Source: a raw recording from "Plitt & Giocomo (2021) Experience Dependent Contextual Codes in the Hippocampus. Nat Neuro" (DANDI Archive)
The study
Head-fixed mice run virtual-reality linear tracks whose appearance can be blended between two extremes (morph 0 and 1) while hippocampal CA1 is imaged through an implanted cannula. It asks how prior experience shapes the way CA1 represents position and context.

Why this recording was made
It is one of many sessions, and the excerpt was not chosen for what it shows. Awake wild-type male R6 belongs to the rare morph group, trained largely on the extremes. Two-photon imaging of the pyramidal cell layer; neurons express jGCaMP7f (AAV1-syn), brighter as calcium rises with firing. Left: fluorescence. Right: same field, rise above each pixel's median in this clip divided by local noise; active cells are bright spots, fine speckle is noise. Steady brightness is therefore removed on the right. Clip 0 to 44.95 s, 140 frames, about 0.32 s apart, each averaging 5 raw frames, then aligned and smoothed over neighbouring frames, so brief events are blurred. Scale not recorded. Lap 28 (morph 1) 2.8-34.9 s; lap 29 (morph 0.75) from 39.9 s; reward 23.0 s; licking 22.9-24.1 and 25.2-25.5 s. The mouse is slow or still at about 22-26 and 30-34 s.

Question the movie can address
Which parts of the field change in fluorescence, when, and does this relate to running, stopping, reward or laps?

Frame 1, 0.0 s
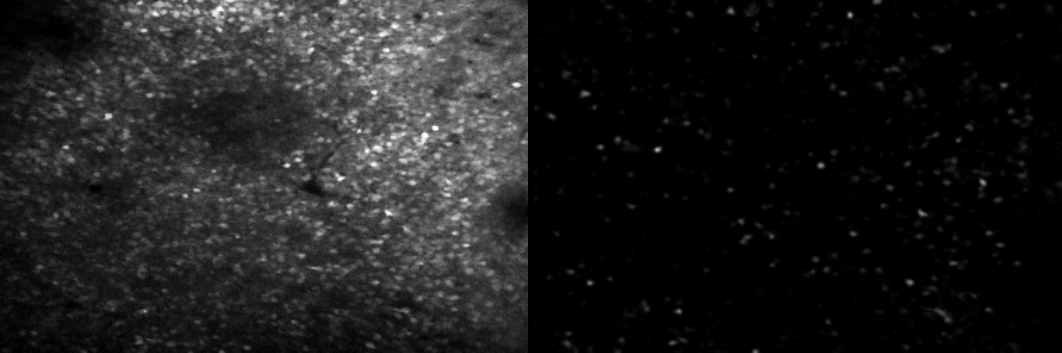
CA1 pyramidal neurons, packed in a thin sheet, fill this field, and jGCaMP7f reports their spiking as calcium enters through voltage-gated channels and is then pumped out, so a somatic signal outlasts its burst: half-decay was about 0.3 s in visual cortex [PMC10060165], but can be longer where indicator or calcium load is high. Dark gaps, including one with a thin branch, are probably blood vessels, which hold no indicator; uneven brightness across the sheet probably reflects expression and depth more than firing. In other CA1 work, inputs from CA3 and entorhinal cortex, shaped by local inhibition, leave most pyramidal cells quiet while a few fire at particular places, and the active set can change between contexts. This mouse learned mainly the two extreme tracks, so a morph 1 lap followed by a morph 0.75 lap touches on how experience governs that change, though two laps cannot settle it.

Lap 28 has not yet begun, yet the network is already active as the mouse runs at nearly 40 cm/s: scattered, soma-sized spots rise above their own medians, most weakly and a few strongly, among many silent neighbours. They form no obvious cluster, as expected if neighbouring cells are driven largely independently. A longer streak low in the close-up could be a neurite or residual tissue motion. One frame cannot separate rising calcium from decaying calcium, nor the faintest spots from noise.

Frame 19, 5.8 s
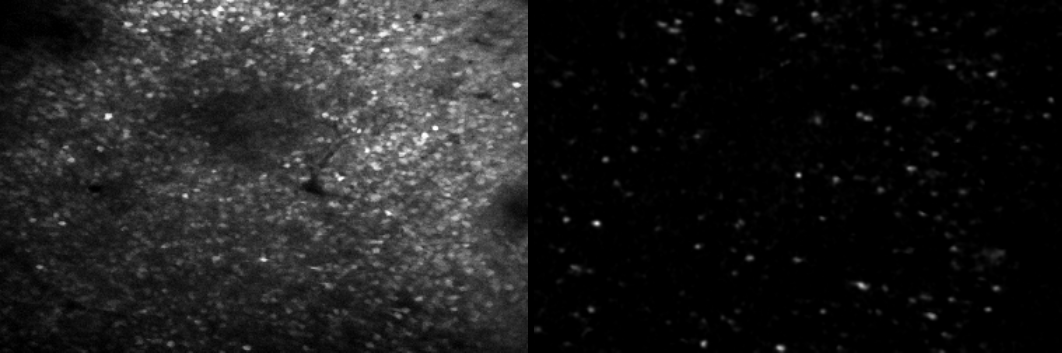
CA1 passes activity from one sparse set of neurons to another as the mouse, already running at about 40 cm/s, leaves the inter-lap period and starts the morph 1 lap. Several cells active at the outset fade, while others climb together between about 1 and 2.6 s, before the lap begins at 2.8 s, so lap onset alone did not recruit them; running, or whatever the mouse sees between laps, could have. One cell at the field's lower edge stays strong until about 3.9 s, then declines; other cells rise later, from about 4 s, and remain active at 5.8 s, including one on the far left that brightens in raw fluorescence too. Apart from the shared pre-lap rise, onsets are staggered, as expected if cells respond at different track positions, though one traversal cannot show place tuning.

Even at this speed most signals take two to three seconds to halve, far longer than the 0.3 s reported for jGCaMP7f elsewhere [PMC10060165]. Because the slowness is shared by nearly all cells, it probably reflects slow calcium clearance or heavy indicator loading as well as continued firing. A patch broader than one soma swells to a peak near 4.5-4.9 s and then weakens, perhaps neuropil or an out-of-focus cell.

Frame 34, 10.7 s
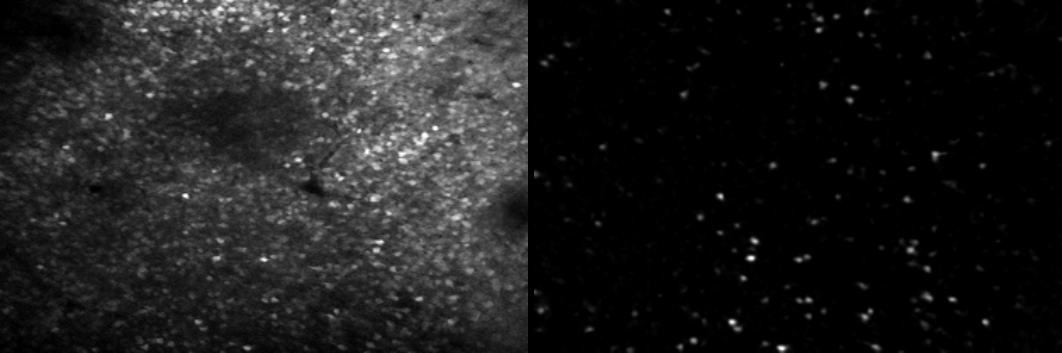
CA1 continues to change which cells are active during the morph 1 lap, without lick or reward, so neither can explain the turnover. The mouse keeps moving but slows from about 43 to about 17-20 cm/s near 6 s, so speed could contribute as well as position. The far-left cell that was strong at 5.8 s has lost about two-thirds of its signal by 10.7 s, and a compact cell near the field's centre falls faster, to a third by about 7.4 s and to nothing by 10.7 s. Others take over by 7.4 s: one, already weakly active, brightens sharply and stays strong through 10.7 s, while a touching pair peaks around 7.4-8.4 s and then weakens. A cell just above the persistent one climbs only from about 9.1 s.

These staggered, overlapping time courses fit cells driven in turn along the track, each signal then clearing slowly, though elapsed time could also order them. Active cells now seem commoner in the lower half, perhaps by chance, since CA1 place fields generally show little anatomical order. A faint diffuse signal beside the right-edge dark gap peaks near 7.8 s, perhaps neuropil or a fine arbor. The field-wide speckle at 8.4 s is probably noise, not a population burst.

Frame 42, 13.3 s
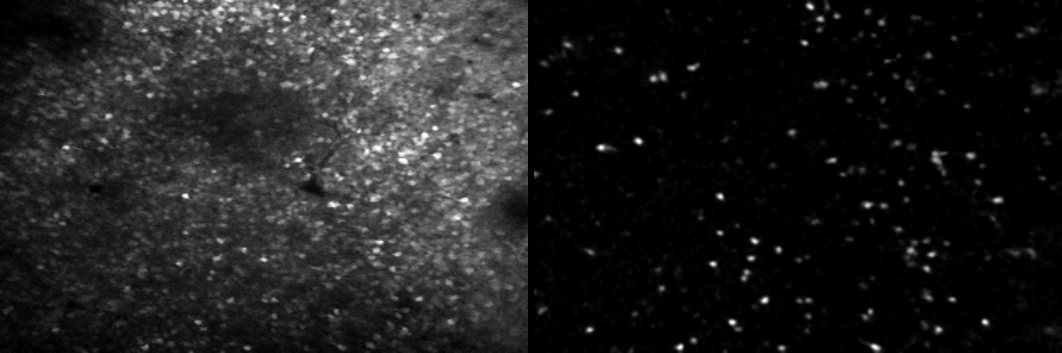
CA1 recruits cells faster than it loses them here, so the active set roughly doubles although no reward, lick or stop falls in this interval; the mouse runs steadily at about 15 cm/s. Two neighbouring cells on the left, weak at 10.7 s, are climbing by 11.0 s, reach half strength by about 11.6 s and stay bright. Another pair right of centre appears at about the same time, its right member leading before the left overtakes it. A cell near the right edge climbs steadily from about 11.5 s. The long-active cell of the last note weakens by 13.3 s while the one just above it stays strong. Such staggered onsets, rather than one synchronous burst, fit overlapping place fields. Slow clearance adds to the growth, since almost no earlier signal has gone by 13.3 s.

A branched signal on the right spreads from a spot into a forked shape by about 12.0 s and persists, perhaps dendrites or touching somata. The thin vessel branch also looks slightly clearer, so a small focus shift may contribute to this and to the wider increase. Upper-half cells have joined, weakening the lower-half bias I suggested.

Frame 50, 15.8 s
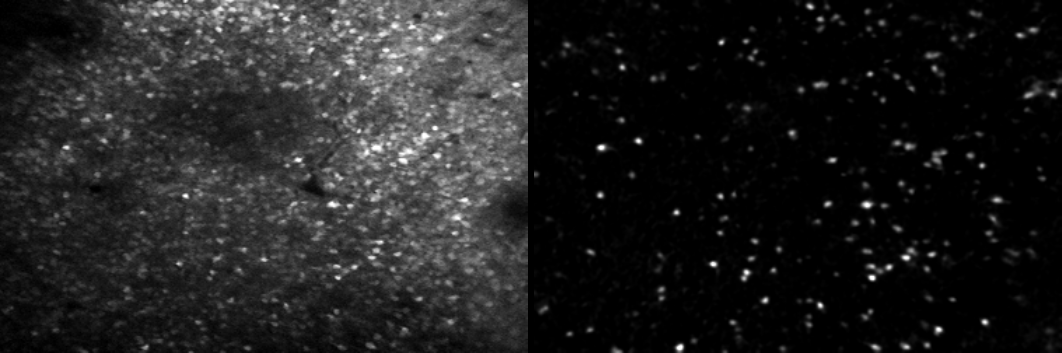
CA1 keeps adding active neurons while only part of the earlier set declines, again with no lick, reward or listed stop. Low on the right, one cell climbs from faint at 13.3 s to among the brightest by 14.9 s. A cell in the nearby cluster overtakes its neighbours by 15.5 s as an adjacent cell fades. Several left and central cells also emerge by 15.8 s, whereas some strong lower-central cells dim. The left member of the right-of-centre pair keeps strengthening, so its input has probably outlasted one burst.

Close neighbours rising and falling separately argues against shared neuropil or whole-field motion as the main cause, and fits separately driven cells with overlapping place fields. The forked signal loses its tail and resolves into compact spots, favouring touching somata over a dendrite. An irregular signal at the upper right edge grows and sharpens, perhaps from neurites, though slight tissue motion could contribute.

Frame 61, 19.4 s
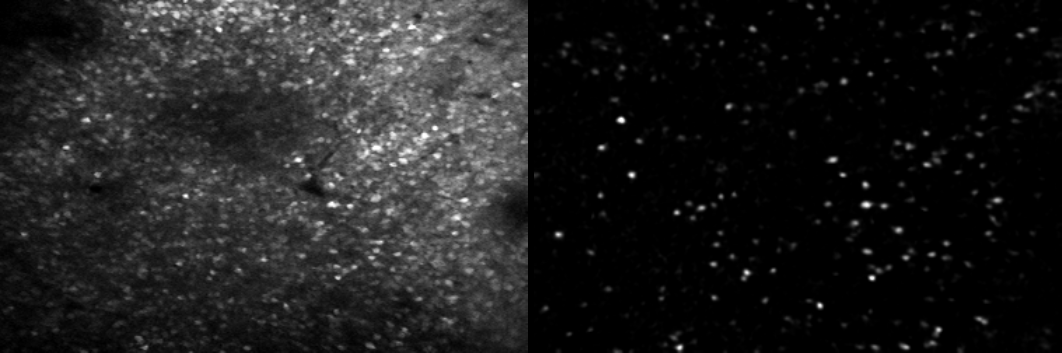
CA1's active set now thins, with losses outpacing gains from about 17 s, several seconds before the reward and the listed slowing. Low-right and lower-central cells that were strong at 15.8 s weaken at different rates, one near the right corner losing a third of its signal by about 17.8 s. The signal at the upper right edge also weakens.

Recruitment continues alongside. On the left, a cell already rising at 15.8 s is strong by 16.5 s and stays so; a second climbs beside it to peak near 18.4 s, and a third, farther left, climbs from about 17 s, while an established neighbour dims. Right of centre, a cell just above the persistent pair rises by 16.5-17.1 s and then declines, yet its neighbour stays strong.

These opposite time courses fit cells entering and leaving overlapping place fields, although a focus shift could contribute to the shared slow fade, as the vessel branch looks clearer by 19.4 s. In the forked cluster, one member brightens as its centre dims, further supporting separate somata.

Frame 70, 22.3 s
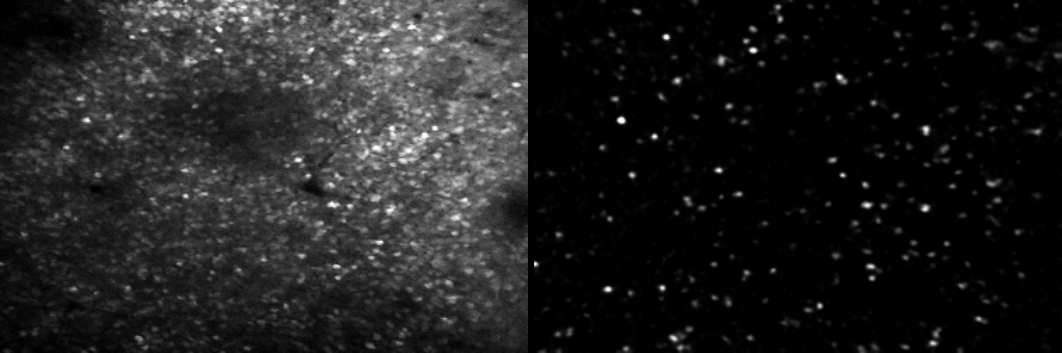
CA1 hands activity to a new set of neurons as the mouse nears the reward, and most of these cells switch on before the listed slowing at about 22 s. In the upper field, one cell is strong by 20.0 s and another climbs from about 20.4 s to near its peak by 21.3 s. A new member of a touching pair appears by 21.3 s and outshines its partner. A low-left cell builds gradually over the same second or so. Several more appear by 22.0-22.3 s, around the slowing but before reward or licking, so they could follow position, deceleration or reward expectation; temporal smoothing blurs their exact onsets.

The far-left cell recruited around 18 s fades, and the persistent right-of-centre cell weakens, while the left cell strong since 17.1 s stays bright. This mixture argues against a network-wide switch. In other CA1 work, some cells fire on approach to reward, but this single lap cannot identify them. A broader swelling patch nearby may be neuropil or overlapping cells.

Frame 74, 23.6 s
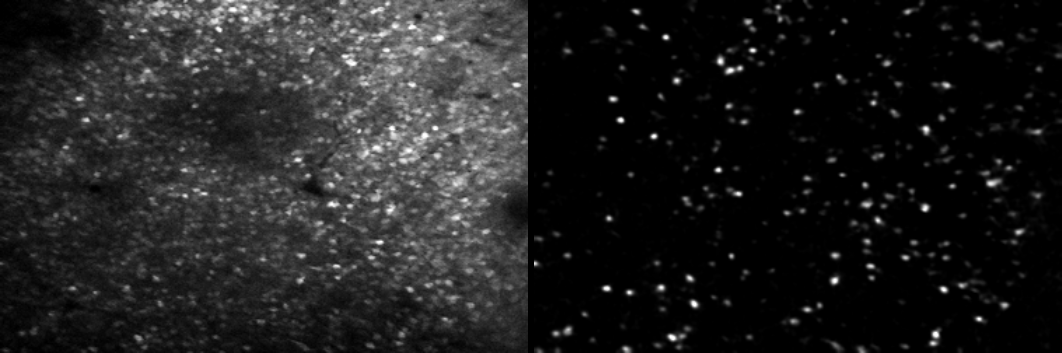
CA1 enlarges its active set as the mouse slows, receives reward and licks, but recruitment begins before reward at 23.0 s. On the right, one cell visible faintly at 22.3 s climbs steadily to become very bright by 23.6 s, and another strengthens from 22.6 s. A low-right cell becomes clear only at 23.0 s and is among the brightest by 23.6 s. In the upper field a close pair emerges around 23.0-23.3 s, and low-left cells also join.

Upper-field cells that were strong at 22.3 s fade, while a bright cell right of centre barely changes, so the network is not simply switching on together. Reward-zone position, slowing, expectation, taste and licking overlap here, and smoothing blurs onsets near reward, so none can be singled out. In other CA1 work, some cells fire at reward sites. The vessel branch changes appearance by 23.6 s, so slight tissue movement, perhaps from licking, may add to the fainter late signals.

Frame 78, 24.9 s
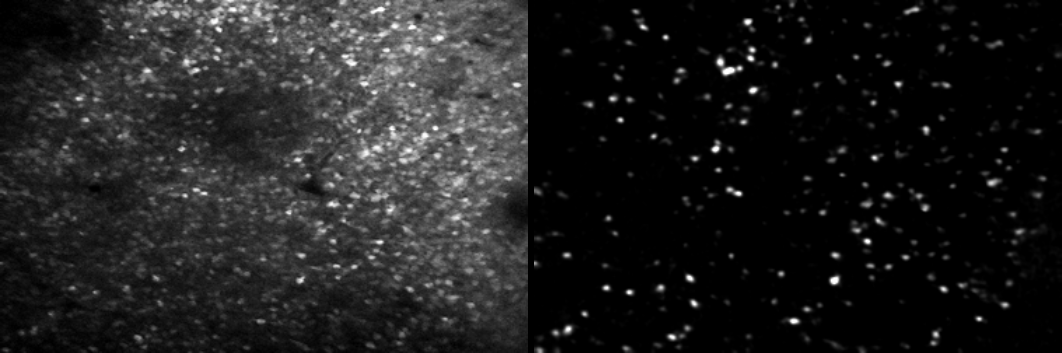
CA1 keeps exchanging active cells while the mouse is slow or still after reward, so movement through successive place fields is a weaker explanation here than during running. In the upper field, a cell beside the bright cluster climbs from faint at 23.6 s to strong by 24.3 s, and another just below it appears at 23.9 s and is very bright by 24.6 s. Farther down, the lower member of a close pair overtakes its partner by 24.6 s as a nearby cell fades. The very bright right-hand cell of the last note and several left cells also decline.

The recruited cells begin rising during licking and stay bright after it stops at 24.1 s, so they do not simply track licking; slow calcium clearance could account for part of that. Reward consumption, immobility or remaining in one place could each drive them. In other CA1 work, ripples reactivate cells during rest, but these staggered, sustained rises do not resemble one brief synchronous event, and smoothing could hide ripples.

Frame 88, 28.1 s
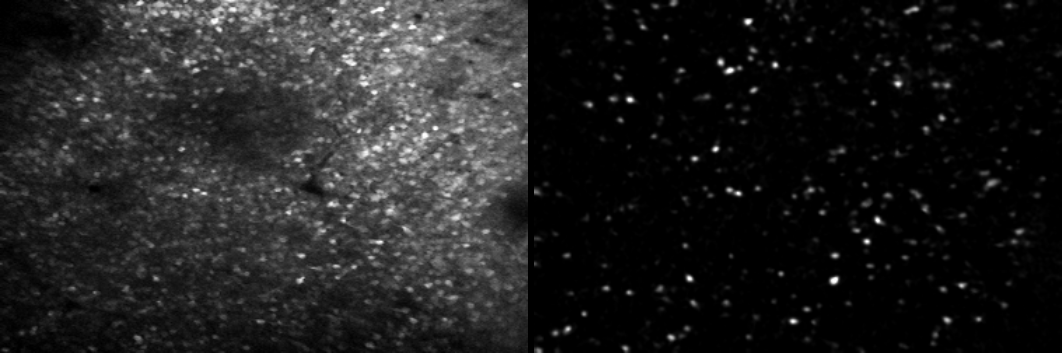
CA1 holds its active set while the mouse stays in the reward zone, then lets it fade once running resumes. Cells strong at 24.9 s keep about 97% of their signal on average at 26.2 s, with few newcomers, and the second lick bout at 25.2-25.5 s brings no obvious new group. The slow period ends near 26 s; from about 26.5 s many cells decline together, and by 28.1 s the group averages about 73%. Leaving the reward zone or starting to run has therefore probably removed their drive, with slow calcium clearance turning that loss into a fade of seconds.

The fade is selective. The upper-field cell that was very bright at 24.6 s declines steadily, as do several lower-left cells, while a bright lower-central cell barely changes. A few cells strengthen: one beside the upper cluster and one on the left by about 26 s, and a low member of the right-of-centre group by 27-28 s. Cells that hold a plateau for three seconds probably keep firing, perhaps because position changed little during the stop; those that merely fade need not. A small whole-field brightness change near 27 s may slightly alter the shared fade.

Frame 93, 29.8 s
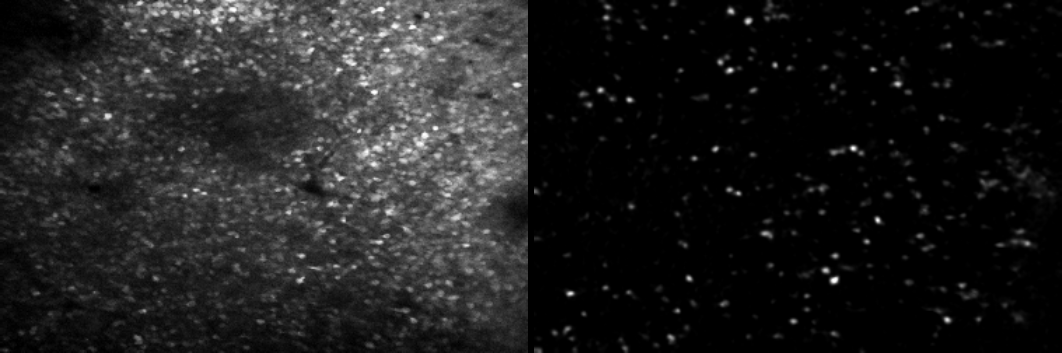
CA1 resumes recruiting neurons while older signals continue to fade, as the mouse moves on from about 409 cm toward 442 cm, slowing on the way and without licking or reward. In the right half, a cell absent at 28.1 s appears by 28.8 s, is strong by 29.1 s and stays bright, while a close neighbour follows more weakly by 29.8 s. A second cell emerges beside the persistent bright lower-central one by 29.1-29.8 s, and a few left and low-left cells also strengthen. Upper-field cells fade, as does a pair in the right half.

This staggered exchange fits renewed movement through place fields after the stop, though elapsed time or deceleration could contribute. The lower-central cell has outlasted the post-reward stop, still near its plateau, so immobility alone probably does not sustain it.

A diffuse, irregular signal begins beside the dark gap at the right edge around 29 s and spreads by 29.8 s. Raw fluorescence rises there while the field as a whole dims slightly and the tissue stays in register, so local calcium is the likelier cause; neuropil, dendrites or glia could all produce it.

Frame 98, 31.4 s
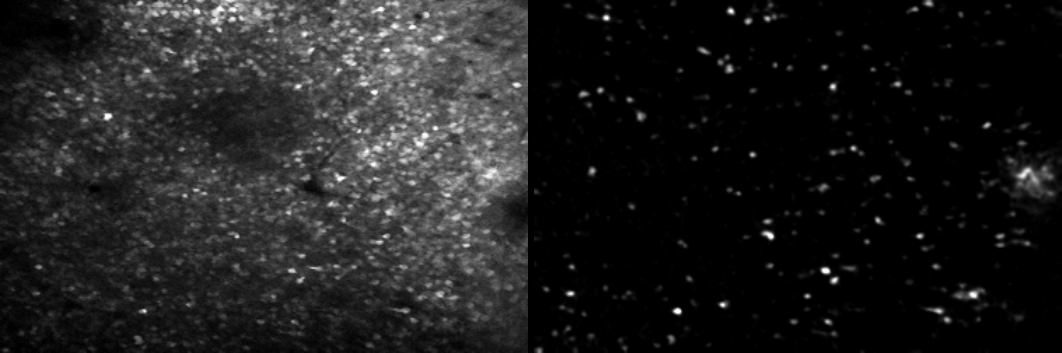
A bushy structure beside the dark gap at the right edge strengthens steadily, from about 29 s, as scattered CA1 cells keep exchanging activity. Its bent core rises first and fine processes follow, both brightening in place, and raw fluorescence rises too. The slow growth and many-branched territory resemble an astrocyte, possible if the syn promoter leaked into glia, though astrocyte somata are sparse in the pyramidal layer [PMC11089000]; a neuron's dendrites or local neuropil could look similar. The rise began as the mouse was already decelerating, at a mean of 7 cm/s over 28-30 s, on reaching 442 cm, so slowing, arrival there and movement a few seconds earlier all remain possible triggers.

Meanwhile the active set begins to grow although the mouse has stopped. Two low-left cells gain strength, one becoming very bright by 31.4 s, a far-left cell climbs from almost nothing, and one member of a low-right cluster also becomes very bright. Several upper-field and right-half cells fade, and the persistent lower-central cell weakens as its recently recruited neighbour overtakes it. Standing still at one place, movement through place fields cannot order these onsets; immobility, delayed input or internal drive could, without reward or licking.

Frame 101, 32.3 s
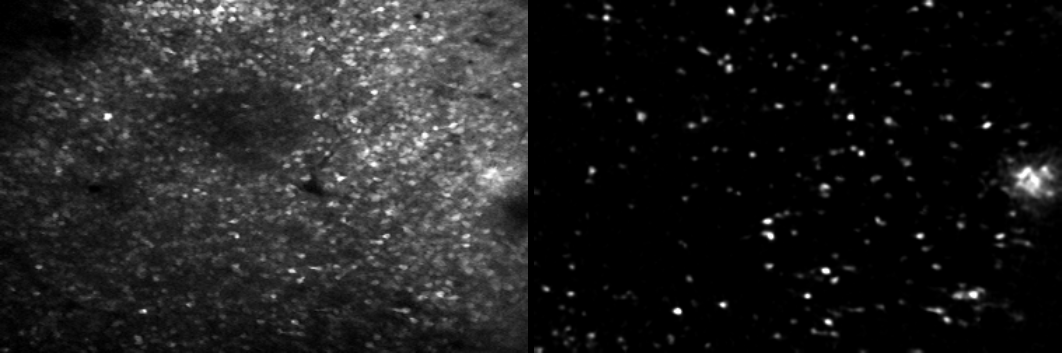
CA1 keeps recruiting neurons during the stop, so its active set grows by about a third between 31.4 and 32.3 s while the mouse stands at 442 cm. One right-half cell appears by 31.7-32.0 s and is strong by 32.3 s, another near the right edge brightens from 31.7 s, and in a central close pair the upper member catches up with its bright partner. Almost no cell drops out. With position fixed, passage through place fields cannot explain this; in other CA1 work place cells still signal location during immobility, more so when the animal is aroused [PMC13400744], and ripple-related drive is also possible though unresolved here.

The bushy structure beside the right-edge dark gap also keeps gaining calcium, having climbed for about 3 s. Its bent core was followed about 0.7 s later by a near-simultaneous rise across the arbor, whose bright area expands several-fold as branches fill. It spans roughly eight soma widths and its edge does not travel. Astrocyte events often build over seconds, but in CA1 they typically pass from distal processes toward the soma [PMC11089000], so a core-first rise is not clear support. Dendrites, neuropil, or a local calcium event induced by syn-driven indicator expression [PMC11265795] remain possible.

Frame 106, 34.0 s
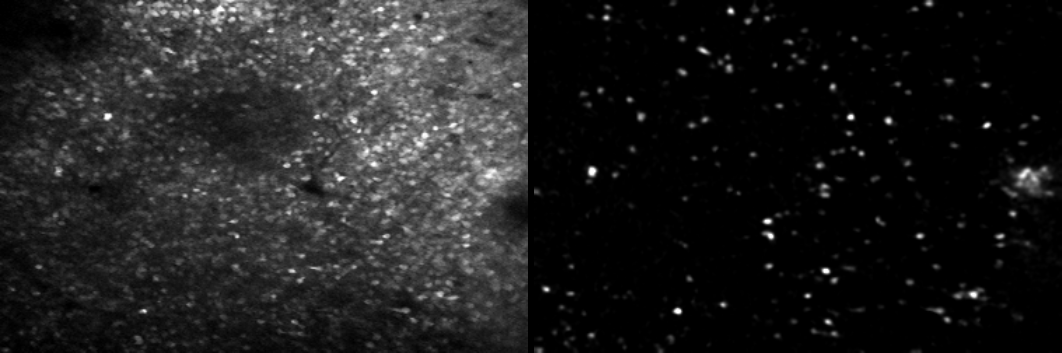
CA1 stops adding cells and begins to thin after about 33 s, while the mouse is slow at 442 cm. Most signals are still above half their level at 34.0 s, so the set recruited during the stop largely persists, and slow clearance helps it do so. A few cells switch: a far-left cell, already moderately active, surges from about 33.0 s to become very bright by 33.6-34.0 s, and one just below the bushy structure strengthens slightly. A lower-central cell and the low-right cluster weaken. The whole field brightens by a few per cent at 33.0 s and then dims, so part of the shared fade need not be neural. Without reward or licking, internal network drive is one possible cause of the surge.

The bushy structure has passed its peak, at about 32.7 s, and is clearing calcium. Its lower core and outer haze dim most, losing half their rise in about 1.6 s, the bent upper ridge holds out longer, and a short process at its lower left briefly stands out as the rest fades. Pumps returning calcium to stores or out of the cell probably drive this fall. The haze clears no more slowly than neuronal somata in this clip, so its decay does not favour an astrocyte over dendrites or neuropil.

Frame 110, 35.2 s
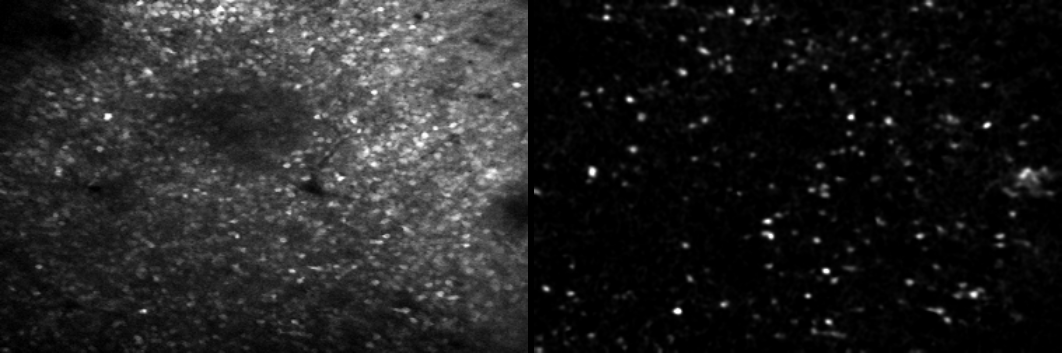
CA1 largely keeps its active set as the mouse runs off again and lap 28 ends at 34.9 s, so leaving the track causes no immediate network-wide switch. The bright far-left cell and the lower-central and low-left cells stay active through 35.2 s. Only one frame follows the lap end, however, and slow calcium clearance and smoothing could hide an early change.

Exchange continues in a few cells. In the upper left, a weakly active cell climbs from about 34.3 s to strong by 35.2 s, beginning before the lap ended. In the right half, a loose group of touching somata or processes brightens gradually and a faint cell low in the close-up emerges by 34.6 s, while a long-bright neighbour dims slightly.

The bushy structure's haze and lower core keep fading as the upper ridge holds out, so two parts with different kinetics are separating; the ridge now clears as slowly as many somata do, which leaves its cell type open. The fine speckle growing from 34.9 s comes with a rise of about 4% in the field's raw brightness as running restarts, so it may include weak neuropil activity or a slight focus change as well as noise, but not widespread strong firing.

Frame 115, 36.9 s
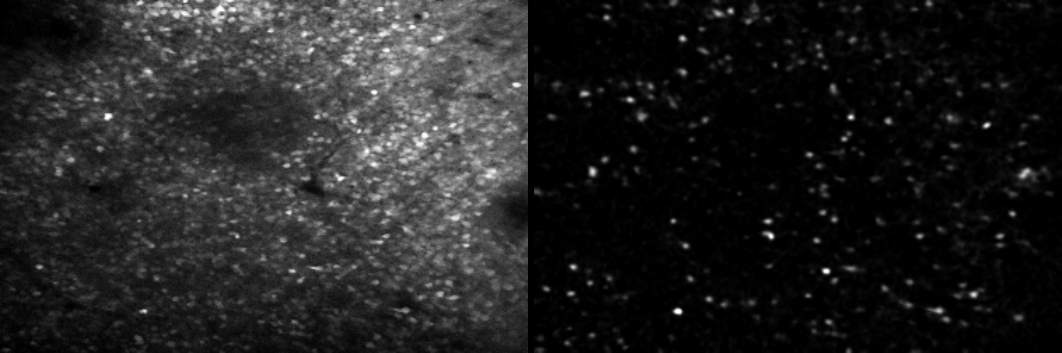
CA1 gradually replaces part of its active set in the gap between laps, while the mouse runs at about 35 cm/s, with no abrupt reset in the two seconds after lap 28 ends. The far-left cell that surged during the stop fades slowly from its peak, a right-of-centre cell dims, and the upper member of a lower-central pair weakens while its partner stays strong. Such fades are no slower than most in this clip, so clearance alone could produce them. The brightest low-left cell barely changes, and a plateau that has lasted several seconds suggests continued firing there.

Other cells join: a loose group at the upper left strengthens from about 35.9 s, left and low-left cells emerge by 36.2 s, and low-right cells, with an elongated signal that may be a neurite, brighten by 36.2-36.5 s. Two of the left-hand recruits also rose in the seconds before lap 28 began, a first hint that the inter-lap run calls up the same cells each time. Running or what the mouse sees between laps could drive them, since no reward or licking occurs.

The bushy structure's haze and side branches are nearly gone while the upper ridge lingers, so calcium removal differs between its parts or input to the ridge continues.

